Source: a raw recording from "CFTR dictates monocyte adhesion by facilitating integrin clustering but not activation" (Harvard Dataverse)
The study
The authors ask how CFTR, the channel mutated in cystic fibrosis, influences monocyte adhesion. Flow-chamber recordings were made on three days, with or without the chemokine CCL2 and with 0, 10 or 50 µM CFTR inhibitor.

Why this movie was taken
It is one of several fields of the inhibitor-without-CCL2 condition (no CCL2 is inferred from the folder label). "Rolling" names the assay, not what each cell does. Monocytes, source not recorded for this assay, are in a chamber that the paper describes as coated with P-selectin and ICAM-1. Single-panel transmitted light with DIC-like relief; nothing is fluorescently labelled, so integrins cannot be seen. Dark bands at top and bottom appear to be channel walls. Flow direction is not recorded for this file; most recordings of the study run right to left. Shear stress, inhibitor compound and timing, and time since perfusion began are unknown. 512 × 512 px, about 0.97 µm per pixel (inferred). Every third raw frame is shown: 200 frames, 0.3 s apart, 0 to 59.7 s, so fast cells may be hard to follow. No registration or shading correction; cell density differs between fields.

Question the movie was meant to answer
How do monocytes treated with 10 µM CFTR inhibitor, without CCL2, move along or stay on the coated surface under flow?

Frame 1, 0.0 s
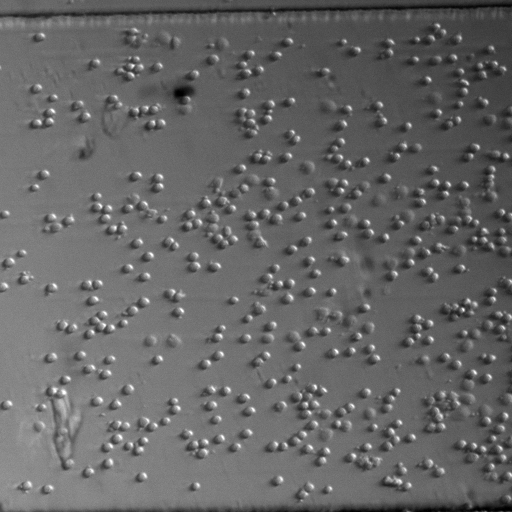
Monocytes lie on a chamber floor coated with P-selectin and ICAM-1, a reduced version of an inflamed vessel wall. In vessels, monocyte PSGL-1 forms brief, force-bearing bonds with P-selectin that slow the cell into rolling. Chemokines such as CCL2 then activate the β2 integrins LFA-1 and Mac-1, which bind ICAM-1 and bring the cell to arrest. CCL2 is absent here, so any firm holding would have to come from selectin bonds alone, from basal integrin activity, or from integrins primed in some other way. The 10 µM CFTR inhibitor asks whether loss of channel function shifts that balance, which needs the other conditions for comparison.

Several hundred cells have already accumulated, more densely on one side of the field. Most are sharply focused, round and about 10 µm across, without the flattened, spread outline of a crawling monocyte, so they have probably settled at the floor and made little contact area. Many sit in pairs, chains or clumps, perhaps because captured cells snag others, though settling or clumping beforehand would look similar. Some rough-edged clusters may include platelets or cell fragments. Paler, blurred cells lie at another height, perhaps above the floor. One frame cannot separate rolling from arrest; displacement over the next seconds will.

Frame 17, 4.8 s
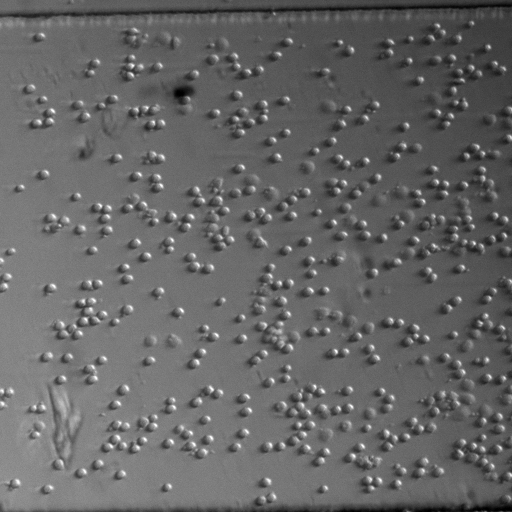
Flow is pushing the monocytes leftward, and the floor bonds resist it to different degrees. Over these 4.8 s about half of the sharply focused cells move less than 1.5 µm, so they hold firmly or nearly so without CCL2; selectin bonds alone or basal integrin activity could do this. About a quarter creep more than 5 µm downstream, mostly at 1 to 3 µm/s, staying round and in contact with the floor. That fits slow rolling, probably on P-selectin bonds that break at the rear as new ones form in front.

A clump of about ten monocytes instead tears loose after 0.3 s, leaving two members behind. It covers about 100 µm by 1.2 s, at 150 to 200 µm/s, which is probably close to free transport, and passes beside a group of five or six slow cells without carrying any away. It then stops within one frame interval, almost rests from about 2.1 to 3.3 s beside other cells, and moves on, some 180 µm in all. A clump catches more drag, so its few bonds probably fail together until it snags or forms new ones. Clusters therefore also move and rearrange, rather than simply accumulating.

The blurred cells stay fixed, so they are not drifting in the stream; they probably adhere to another surface, perhaps the opposite wall.

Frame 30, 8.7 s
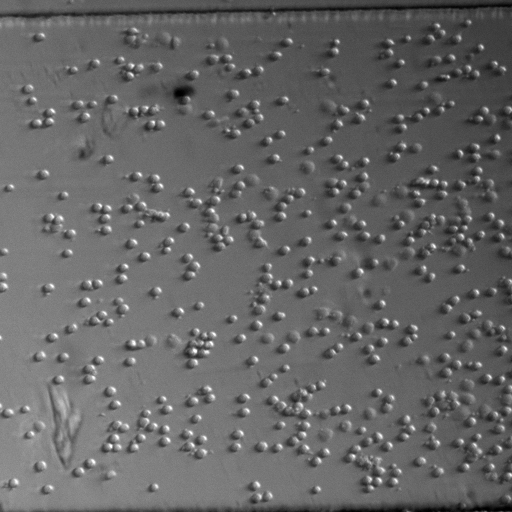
Monocyte clumps keep cycling between slipping and holding. One sweeps downstream in bursts, averaging 40 to 50 µm/s until 5.7 s, then brakes within a few seconds to a few µm/s as it reaches slower monocytes, and they end as one group of about ten. Contact probably shares the drag with cells already bonded to the floor; in other leukocytes, PSGL-1–L-selectin bonds between cells can do this. Simple obstruction would look much the same.

The reverse happens farther downstream. Between 6.3 and 6.9 s about three monocytes break from a group and run some 15 to 20 µm onto four slower neighbours just ahead. The joined cells hold for only about 0.3 s more, then slide off together from 7.5 s and have left the field by 8.4 s, apart from one or two that stay. The added cells probably overloaded bonds that had held until then, so a group resists only as well as its anchored members, and failure is sudden.

A few monocytes also appear just downstream of the braked clump within 0.3 to 0.6 s, so they probably arrived quickly and were caught. Most single cells still creep at up to about 5 µm/s or hold, all still round, so the mixture of slow rolling and holding persists without visible spreading.

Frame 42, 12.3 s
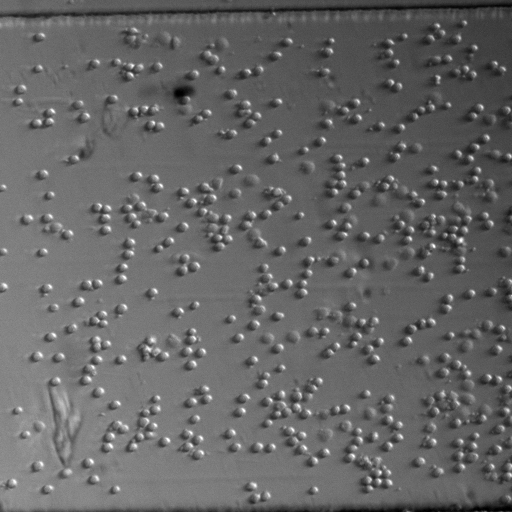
The group of about ten monocytes splits where its floor attachment is uneven. Between 9.9 and 10.5 s roughly half the cells tear away and travel about 30 µm downstream, near 50 µm/s, while about five stay behind almost in place. So the contacts between these cells were weaker than the grip of the anchored ones, and the group did not share drag for long.

The freed clump then slows to about 5 µm/s, rearranging as it goes, although no sharply focused cell lies directly ahead of it. Its own members probably formed new floor bonds, so braking does not require snagging on neighbours, which weakens obstruction as a general explanation. A smaller trio ahead slides about 35 µm and slows beside slower monocytes, where snagging remains possible.

Singles differ just as much: a lone cell rolls at about 10 µm/s near the channel edge, while others elsewhere hold position. All stay round, with no visible spreading.

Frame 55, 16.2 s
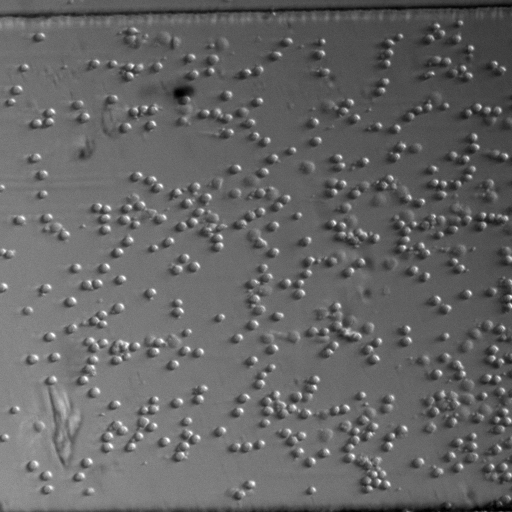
Anchored monocytes here act as brief holding points for mobile ones. In a chain of about five, one anchored pair barely moves for the whole interval. By 13.5 s its upstream neighbours have swung past it to the downstream side; they hang there for about a second, then break free between 14.7 and 15.0 s and travel some 20 µm to the next group within that 0.3 s, at 60 µm/s or more. That pause fits temporary cell–cell contact, perhaps PSGL-1–L-selectin bonds, though new floor bonds that then failed would look the same.

In the crowded upstream region, a clump works past slower cells for roughly 100 µm, alternating between about 10 µm/s and jumps of 50 µm/s or more, the last of which leaves part of the clump behind. Contact with neighbours therefore does not guarantee capture.

The clump freed earlier keeps moving at about 7 µm/s until it lies beside slower cells, so its braking was slow rolling, not arrest. Many singles still hold or creep, round and unspread.

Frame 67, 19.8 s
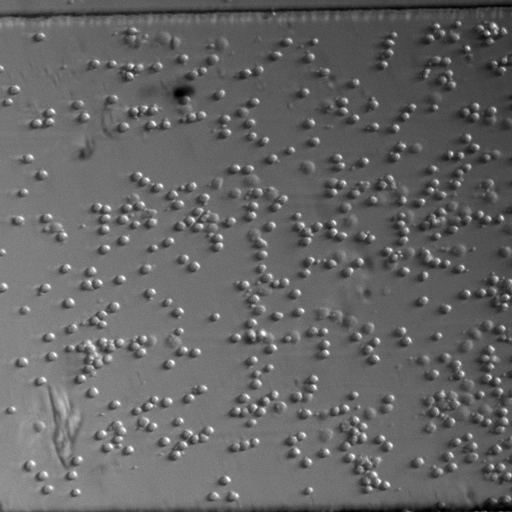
Monocyte clumps keep slipping because their members' floor bonds cannot hold the shared drag for long, while anchored cells in their path often stay put. One clump of roughly six travels about 85 µm in 3.6 s in bursts, its speed varying between about 10 and 60 µm/s. It crosses two holding pairs without carrying either away and sheds a member on the way, so those pairs grip the floor more strongly than they stick to the passing cells. Contact alone therefore does not ensure capture. The clump also overlaps pale, blurred cells without shifting them, which strengthens the view that they adhere at another height.

A second clump, compact until about 18.6 s, opens by 18.9 s into a loose chain reaching a monocyte that holds still, and the chain persists to 19.8 s. Unequal floor bonds on its members probably pull it apart, though flow could also unroll a weakly joined clump.

Near the upstream edge, a cluster of about eight newly appears, so supply continues. Many single cells still hold or creep, round and without visible spreading.

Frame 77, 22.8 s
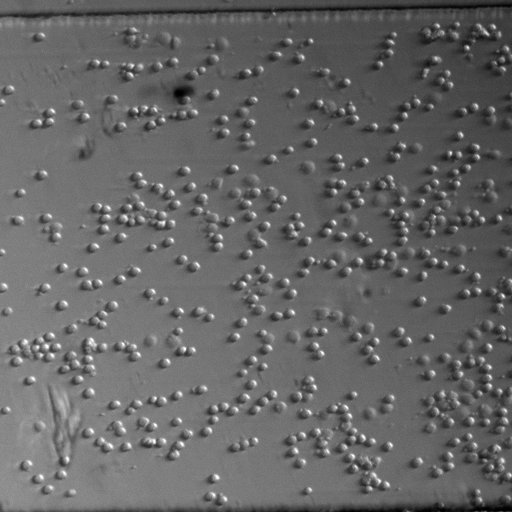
Monocytes that seemed steadily attached can let go abruptly, while fast arrivals add to groups downstream. The large group of about 13 near the downstream edge divides: its leading cells pull away between 19.8 and 20.4 s, hold, and jump again by 21.3 s, while others keep their place, again suggesting floor bonds of unequal strength. A mid-field clump of about eight to ten holds until 20.7 s and is gone by 21.0 s, when only a long smear remains, centred about 100 µm downstream. Smeared cells then reach the downstream group by 21.3 s, and the group is clearly more crowded by 21.6 s. The clump therefore moved at 300 µm/s or more at first, close to free transport, so nearly all its bonds failed together. By 22.8 s around a dozen monocytes lie at the leading edge, with roughly eight behind.

Singles show both transitions. One that had held or crept for seconds is caught leaving at 21.9 s, as a streak stretching downstream from its old place, and is gone by 22.2 s. Another, smeared by speed at 22.2 s, is sharp beside a slow monocyte by 22.8 s, caught by the floor or its neighbour. Many others scarcely move, still round.

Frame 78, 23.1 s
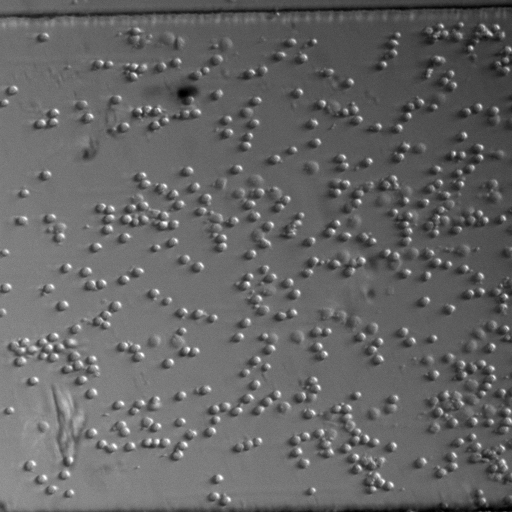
Most monocytes keep their grip here while a few loosely held ones slip between groups. Nearly all cells seem to move about 4 µm upstream, but marks on the chamber shift equally, so the field itself moved and the cells are not rolling against the flow. With that shift allowed for, most monocytes barely change position in 0.3 s, as expected for holding or slow rolling.

Two small groups do slip. Near the downstream edge, a few monocytes leave the rear group while their neighbours stay. A smeared cell now sits against the leading group, probably one of them, having travelled about 20 µm at roughly 70 µm/s. In the crowded upstream half, what is probably a small pair leaves two stationary cells and reaches the next group about 25 µm on, near 85 µm/s. Such sudden release fits simultaneous failure of a few selectin bonds. Whether the new contacts hold is not yet clear. No cell visibly spreads.

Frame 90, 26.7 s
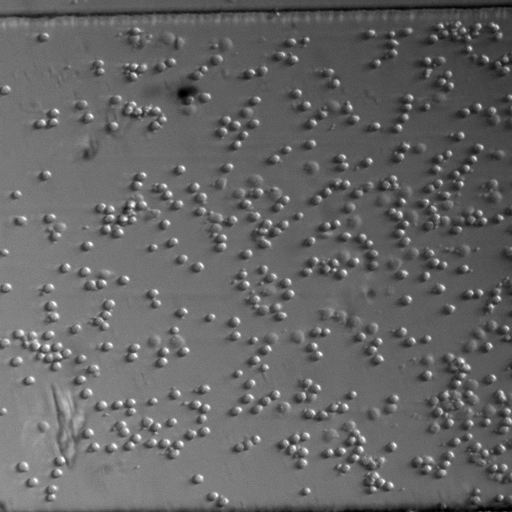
Faster monocytes are catching up with slower ones, so loose chains bunch into clumps, probably because the trailing cells hold fewer or shorter-lived floor bonds. In the crowded upstream half, an arc of about six draws into a knot by 26.1 s, its rearmost cells advancing roughly 25 µm at about 7 µm/s, then loosens by 26.7 s. Nearby, a few monocytes, one smeared by motion at 24.9 s, close about 20 µm onto a lone slow cell, giving a group of about six. Sticking and mere crowding behind a slow leader would look alike here.

Contact still does not secure them. A chain of four or five slides about 20 µm downstream, leaving one anchored neighbour in place. The leading downstream group seems to lose its front cells soon after 23.1 s and refill from behind, so its similar size hides turnover.

Other monocytes hold within a micrometre or two for the whole 3.6 s, while a lone cell near the channel edge rolls at about 5 µm/s. None visibly spreads.

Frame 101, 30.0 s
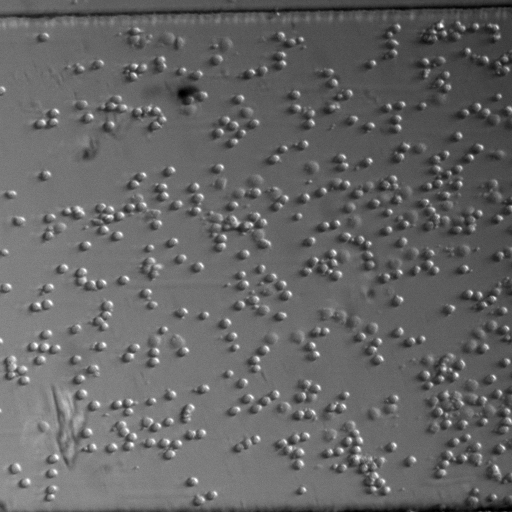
Groups keep losing their weakly bonded members, while the cells that stay show how firmly some monocytes grip without CCL2. At the downstream edge, the group's front part slides about 15 to 20 µm between 27.0 and 27.3 s, then slows to a few µm/s beside a cell that holds; its rear cells creep only a few micrometres throughout. A mid-field knot, compact until 28.5 s, is pulled out from 28.8 s and sheds about three cells that move at roughly 25 µm/s, so the pull of flow exceeds their cell–cell contacts or floor bonds.

Braking again occurs without an obstacle. A small clump sweeps in as a smear at 28.5 s, is sharp by 28.8 s, then advances at only about 7 to 9 µm/s with no sharply focused cell directly ahead, so its own floor bonds probably slow it to rolling.

Elsewhere a trio of monocytes holds without measurable movement for the full 3.3 s. That shows firm short-term holding, but cannot tell integrin bonds from durable selectin tethering. Cells remain round.

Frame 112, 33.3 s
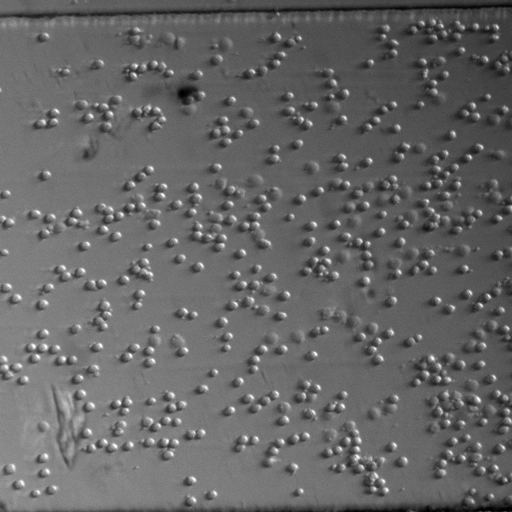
Monocytes are still sorting by how strongly they grip the floor, and the stronger holders show clear persistence. Along the upper wall, about five upstream cells of a row and a touching pair farther downstream stay within about 2 µm for 3.3 s. The row's downstream end behaves differently: it is bunched at 30.0 s, unrolls by roughly 10 µm until about 32 s, then holds too. A lone cell in mid-field first rolls at about 12 µm/s, slows over about 19 µm and ends as the tail of a chain of three behind a slowly creeping pair. Its approach probably reflects fewer or briefer selectin bonds than the pair has.

Growth of a clump can coincide with slowing. The small clump that braked over open floor takes on one or two fast arrivals, seen as a smear against it at 30.0 s and sharp by 30.3 to 30.6 s. It then creeps at only about 2 µm/s, coming up to a slow single cell. Extra floor bonds from the newcomers, contact with that cell, or both could carry the load.

The central mid-field group resists for about two seconds, then from 32.1 s its front cells slip some 10 to 15 µm, leaving rear members behind. Nearer the lower wall, two cells likewise hold while groupmates slide away. None visibly spreads.

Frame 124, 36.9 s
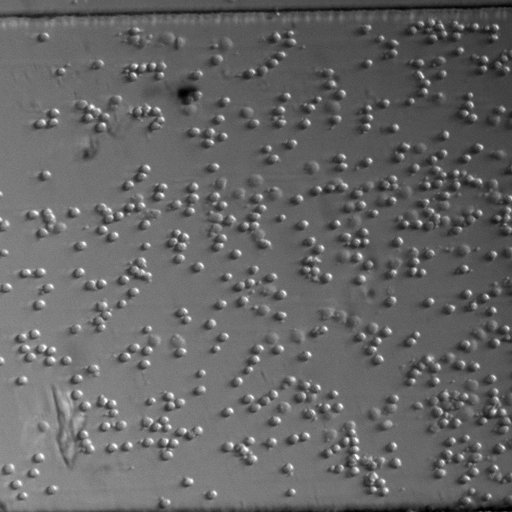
Monocytes use slower neighbours as pivots. A touching pair slips from a holding cell by 33.9 s, moving about 15 µm downstream. The upstream member then swings over its partner to the downstream side within about two seconds, and by 36.9 s a small gap separates them. Flow therefore probably turns the pair around the member with the stronger floor bonds, and their mutual contact, whether specific adhesion or only jostling, lasts seconds.

A lone, nearly fixed monocyte also gathers others. About three cells leave the crowded group upstream, close roughly 20 µm by 36.3 s and form a compact cluster beside it. Another group instead slides 15 to 20 µm together at about 5 µm/s, consistent with collective slow rolling.

The row along the upper wall and the touching pair downstream of it now stay in place almost throughout, extending the hold of the row's upstream members to about 7 s. That strengthens the case for stable attachment without CCL2, but its bonds remain unidentified, and the cells stay round.

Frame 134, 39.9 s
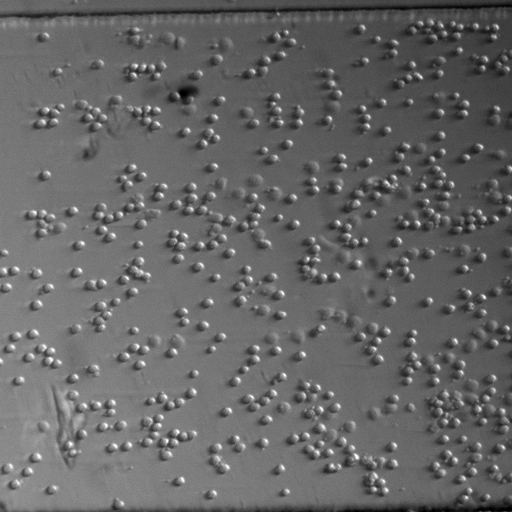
Weakly held monocytes are moving from one temporary group to another, while stable neighbours provide the stopping places. In the lower half, a steep column of about six cells gives way after 37.5 s. Its members tumble some 25 to 35 µm downstream at roughly 10 µm/s, and by 39.9 s several lie against a pair that has scarcely moved. At this modest speed the cells probably roll on repeatedly renewed selectin bonds rather than drift freely. Cell–cell adhesion and crowding could both explain the pile-up.

Farther downstream, a compact clump creeps at about 8 µm/s and opens into a looser group, as expected if its members' floor bonds are unequal. A lone cell by the lower wall rolls about 45 µm, near 15 µm/s, so fast rolling needs no clump's extra drag.

A trio near the downstream edge holds its place and gains one or two cells. The row of about seven near the upper wall also holds, except for an end cell that shifts about 5 µm. None visibly spreads.

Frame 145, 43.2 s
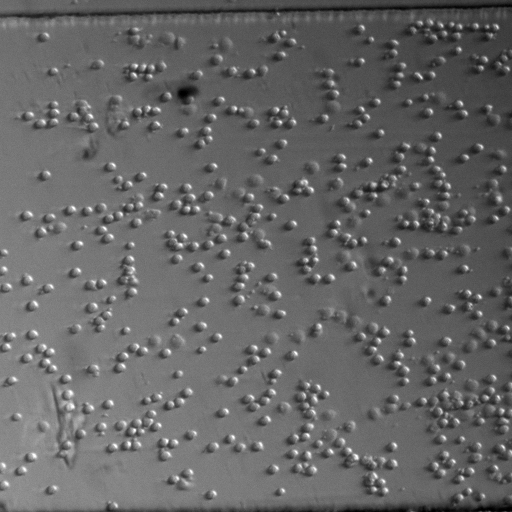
Anchored monocytes are filtering the moving ones. They stop them briefly, then let them go, so the pile-up seen at 39.9 s proves temporary. Middle members of the chain in the lower downstream half leave its stationary rear cell and pack into a tight clump by 41.4 s. By 42.6 s the front has slid about 10 µm farther, leaving three behind. One of these moves only about 2 µm in 3.3 s, so its floor bonds probably outlast its contacts with passing cells.

Elsewhere, one or two smeared cells cover about 30 µm near 50 µm/s, reach a chain by 41.1 s, then slow to about 6 µm/s alongside it. New selectin bonds or obstruction could explain this braking.

In a touching pair, one monocyte holds while the other rolls steadily past at 3 to 4 µm/s. Contact without slowing suggests little cell–cell adhesion here. The row near the upper wall largely holds, still unspread.

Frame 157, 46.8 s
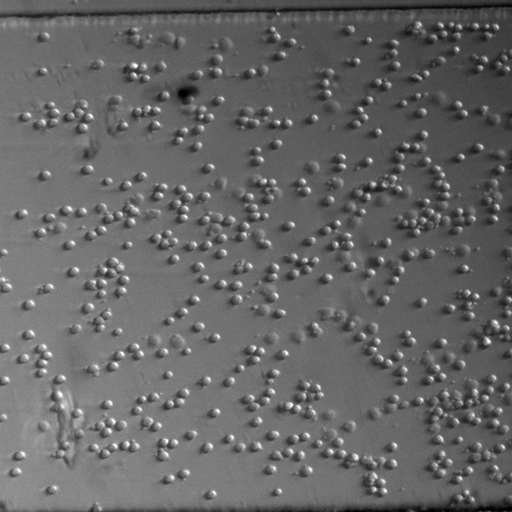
Monocytes under the same flow still span firm holding to rolling, and slowing does not need a neighbour. A lone cell in the upper downstream region rolls about 23 µm at a fairly steady 6 µm/s, probably by renewing selectin bonds, while another farther downstream does not measurably move. In the lower half, a newly arrived cell, smeared at 43.2 s just past a slower neighbour, moves on at about 8 µm/s, then brakes over open floor to about 2 µm/s between 44.1 and 45.9 s, as if it gained floor bonds.

Groups show the same inequality. A steep column bends into an arch from about 44.1 s: its cells move some 10 to 20 µm and gather against a pair that stays put. Nearer the lower wall, a clump splits by 44.4 s, its front packing downstream while rear cells lag.

Along the upper wall, upstream members of a row hold while its downstream end bunches, so attachment varies even within a persistent row. No cell visibly spreads.

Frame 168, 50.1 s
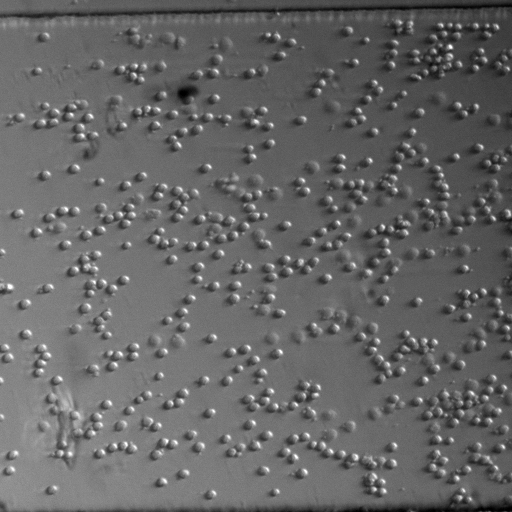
Monocyte supply from upstream continues, and the arriving clumps again meet floor bonds of very unequal strength. Near the upper wall a tight clump of roughly fifteen to twenty cells enters between 48.0 and 48.3 s and travels about 50 µm by 50.1 s, near 30 µm/s. It rolls over a group of four or five monocytes and a trio directly in its path, and both are still in place after it has passed. The wall-side row also stays put. These cells therefore grip the floor better than they stick to the passing clump.

In the lower upstream half, a clump of about six slips in steps. It creeps until 48.9 s, jumps roughly 30 µm in the next 0.3 s, near 100 µm/s, then almost stops against a pair that has hardly moved. Sudden failure of a few selectin bonds, followed by cell–cell capture or simple obstruction, would explain this.

Another clump, in the crowded middle of the upstream half, splits between 48.6 and 48.9 s: its front cells advance some 15 to 20 µm, then slow, while the rear stays. Downstream, part of another cluster slides about 20 µm onto a lone holding monocyte. No cell visibly spreads.

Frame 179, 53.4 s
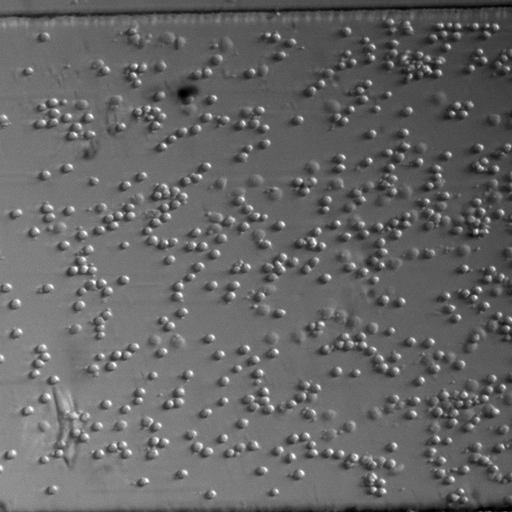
Monocyte clumps crossing holding neighbours still depend on their own floor bonds. In the lower upstream half, a clump of about six to eight cells comes onto an arc-shaped chain in steps: it rests until 50.7 s, jumps about 20 µm, rests again, then between 51.6 and 52.2 s jumps about 40 µm past the chain. On the far side most of it nearly stops while a leading cell rolls on at several µm/s. Most of the chain stays put, so its grip on the floor exceeds any adhesion to the passing cells, although two cells at its lower end slip downstream.

The large clump near the upper wall nearly stops, moving only about 2 µm/s until 52.2 s, then slips again at roughly 10 µm/s. Added floor bonds or the cells it covers probably held it for those two seconds, but not lastingly. Meanwhile another clump of about ten arrives along the upstream edge by 52.2 s and advances near 15 µm/s before slowing, so supply continues.

In mid-field, about three monocytes slide some 17 µm by 51.3 s, then hardly move for two seconds against slow neighbours. Their overlap suggests that some are stacked, so cell–cell capture or obstruction could both hold them. Cells remain round.

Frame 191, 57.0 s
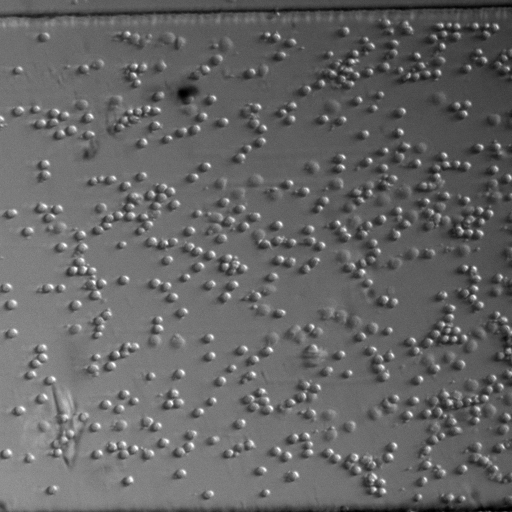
Monocytes keep failing and recovering at the level of floor bonds. Near the upper wall, the large clump that had nearly stopped and slipped again is drawn out into a long row by 54.9 to 55.5 s, then divides. Its front repacks roughly 75 µm downstream of the original clump, while several rear cells stay, so flow overcame the links between members with unequal grip. The wall-side row again stays put.

Along the upstream edge, a clump entering by 54.6 s travels near 25 µm/s, then slows after 55.8 s to about 4 µm/s beside nearly fixed monocytes, where new selectin bonds or obstruction could explain the braking.

Around the arc-shaped chain, several cells bunch into a stacked knot that creeps at about 6 µm/s until 56.7 s. By 57.0 s it is smeared by motion, so its few remaining bonds probably failed together, while the chain's upstream members stay. Cells in sharp focus remain round.

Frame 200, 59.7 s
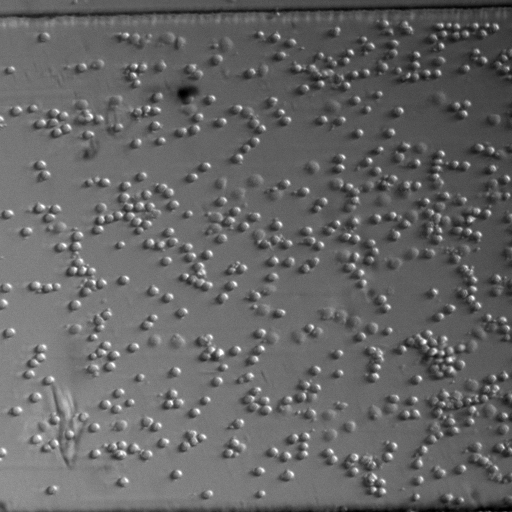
Monocytes still arrive, slip and catch as the movie ends. A clump of about a dozen, seen at the upstream edge from 57.0 s and fully in view by 57.6 s, advances at about 30 µm/s on average into a smaller clump that was creeping at roughly 10 µm/s. They merge by 58.8 s into a partly stacked mass of twenty or so cells that still moves. New floor bonds, cell–cell capture or obstruction could each brake it.

The knot smeared at 57.0 s did break loose. It covers nearly 60 µm in 0.9 s, then slows to about 20 µm/s as it nears slower cells, where about six end up together. Most cells beside its path hold.

The wall-side row again stays put. Over the minute, monocytes without CCL2 therefore range from sustained holding through rolling to sudden release, with no visible spreading. Selectin bonds can explain much of this, but firm holding might involve basal integrin activity. Whether CFTR inhibition shifts the mixture requires untreated cells.

